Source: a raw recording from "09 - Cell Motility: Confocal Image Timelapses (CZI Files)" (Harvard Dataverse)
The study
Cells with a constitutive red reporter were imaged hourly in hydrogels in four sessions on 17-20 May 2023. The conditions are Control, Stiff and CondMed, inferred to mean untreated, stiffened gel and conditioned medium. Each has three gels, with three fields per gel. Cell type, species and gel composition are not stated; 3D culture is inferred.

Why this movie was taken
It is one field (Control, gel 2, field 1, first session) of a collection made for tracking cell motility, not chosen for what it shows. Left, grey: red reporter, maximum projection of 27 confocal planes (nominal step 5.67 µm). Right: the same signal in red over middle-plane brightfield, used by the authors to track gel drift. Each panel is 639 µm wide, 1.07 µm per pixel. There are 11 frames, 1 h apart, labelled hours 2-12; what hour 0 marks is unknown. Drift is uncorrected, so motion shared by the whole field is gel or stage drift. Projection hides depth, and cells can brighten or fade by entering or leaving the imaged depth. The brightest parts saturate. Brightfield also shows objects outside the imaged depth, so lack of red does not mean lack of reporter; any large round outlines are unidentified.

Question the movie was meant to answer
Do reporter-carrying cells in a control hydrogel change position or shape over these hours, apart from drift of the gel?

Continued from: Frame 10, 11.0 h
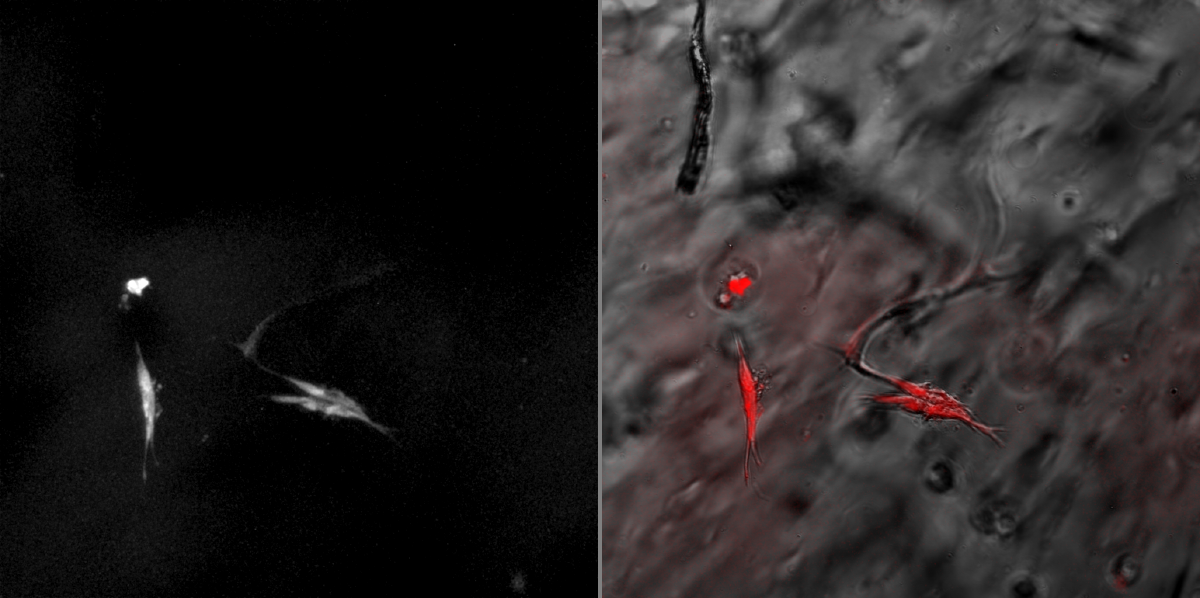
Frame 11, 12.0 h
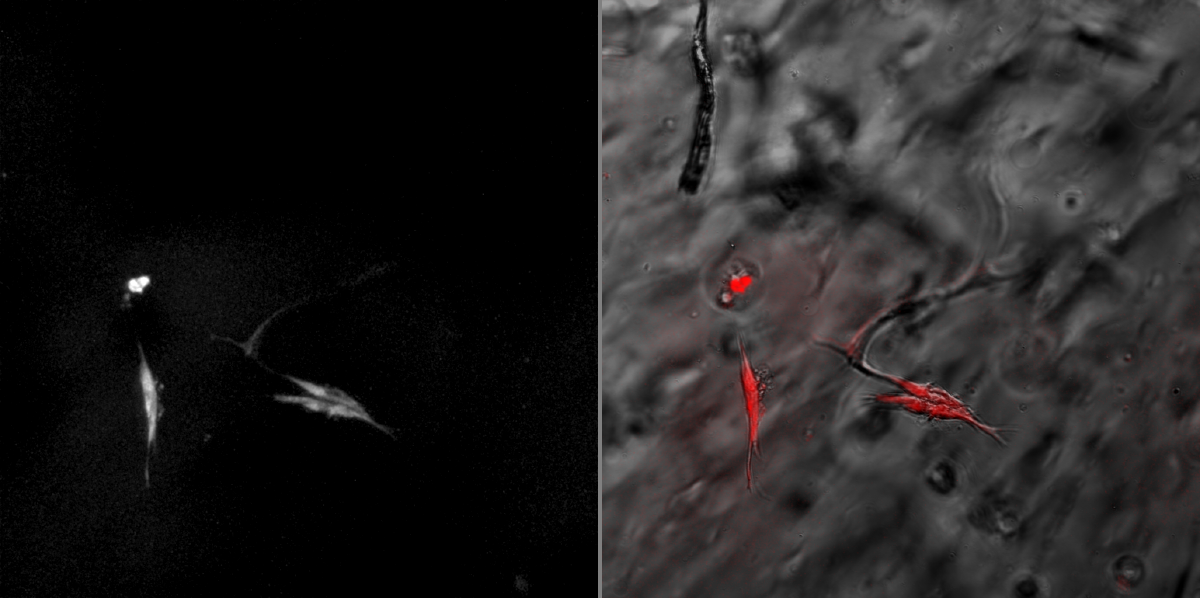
The strand around the bend is filling its spike into a real side branch. Reporter now reaches about 20 µm farther along it, whereas shared drift is only about 2 µm, and the broad triangle has narrowed to a Y-shaped junction. The spike's outline in brightfield gained only a few micrometres, and the bend has lost about a fifth of its reporter, so cytoplasm probably flowed from the bend into the fine extension that formed an hour earlier. The stretch joining the strand to the broader cell has meanwhile faded to a few per cent of the reporter it carried at 2.0 h, while the broader cell's body has kept its brightness relative to the spindle. The strand is therefore behaving like living cytoplasm losing its link to that cell: a process stretched to a thread, or a second cell separating. The dark line in brightfield still bridges the gap, so complete separation is not shown.

The spindle has partly reversed its branch swap: the longer prong regained about 5 µm, and the splayed one shortened by a similar amount and faded in reporter, though it remains visible in brightfield, so 11.0 h was no lasting handover. The broader cell keeps its pointed processes. Across these hours, both cell bodies have stayed anchored to within about 2-3 µm, reshaping without detectable migration.

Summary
Two spread reporter cells behave like anchored cells whose protrusions explore the gel without displacing the body. Probably actin assembly extends the tips, adhesions hold them, and actomyosin contraction withdraws those that fail. None of these was labelled.

The spindle's fine process reached farthest at 3.0 h, had drawn back about 20 µm by 5.0 h and never recovered that length. Its opposite end was forked from the start and fluctuated by 5-15 µm: the short prong shortened at 4.0 h and regrew at 5.0 h, the longer one withdrew at 8.0 h, re-extended by 10.0 h, and the prongs changed in opposite directions at 10.0-12.0 h. The broader cell kept its main processes while its upper margin folded and partly smoothed from 6.0 h onward.

The largest change is in the strand beside it. The broad, two-edged stretch joining it to the broader cell narrowed by 5.0 h, held until 9.0 h, then faded to a few per cent of its starting reporter by 12.0 h. Reporter instead built up at the bend from 7.0 h. The bend grew short spurs at 8.0 h and a spike about 40 µm long at 11.0 h, which filled with reporter at 12.0 h. This makes living cytoplasm likely, though its owner is unproven. The compact source stayed clumped throughout.

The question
Partly answered. The cells change shape, but neither body migrates detectably beyond drift. Between 2.0 and 12.0 h, the compact source, the black fibre and both bodies shift together by roughly 12 µm, about 10 µm of it before 5.0 h, and the bodies stay within about 2-3 µm of that shared motion. Reshaping exceeds this: the spindle's process is about 15-20 µm shorter at 5.0 h than it was at 3.0-4.0 h, and the strand's bend carries a branch at 12.0 h that was absent at 7.0 h. Movements of a few micrometres, or along the depth axis, cannot be excluded. Only two clearly spread cells, plus the strand, are visible in one field, so this says little about control gels generally.

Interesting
1. The strand gathers reporter at its sharpest bend and branches there while its connection to the broader cell drains. It may be a second cell separating, or a process of the broader cell stretched to a thread. In fibrosarcoma cells in synthetic gels, secondary protrusions can stay tethered by a thin bridge or detach (PMC3857815). I am fairly confident of the fading link and the branch, but not of the owner. Membrane and nuclear labels, with full z-stacks at short intervals, would test this. Photobleaching one side would test whether cytoplasm is continuous.

2. The spindle repeatedly remakes its fork without advancing. Adhesions may be too short-lived, or the gel too confining. I am fairly confident of the fluctuation, less of individual prong changes. Adhesion and actin reporters, beads to map gel deformation, and softer or more degradable gels would separate these causes.

3. The compact source keeps its shape and strong signal for ten hours. It could be a rounded living cell, a dead remnant or autofluorescent debris. I am confident it persists, not what it is, since saturation hides changes. Viability and nuclear dyes, lower exposure and spectral imaging would distinguish them.

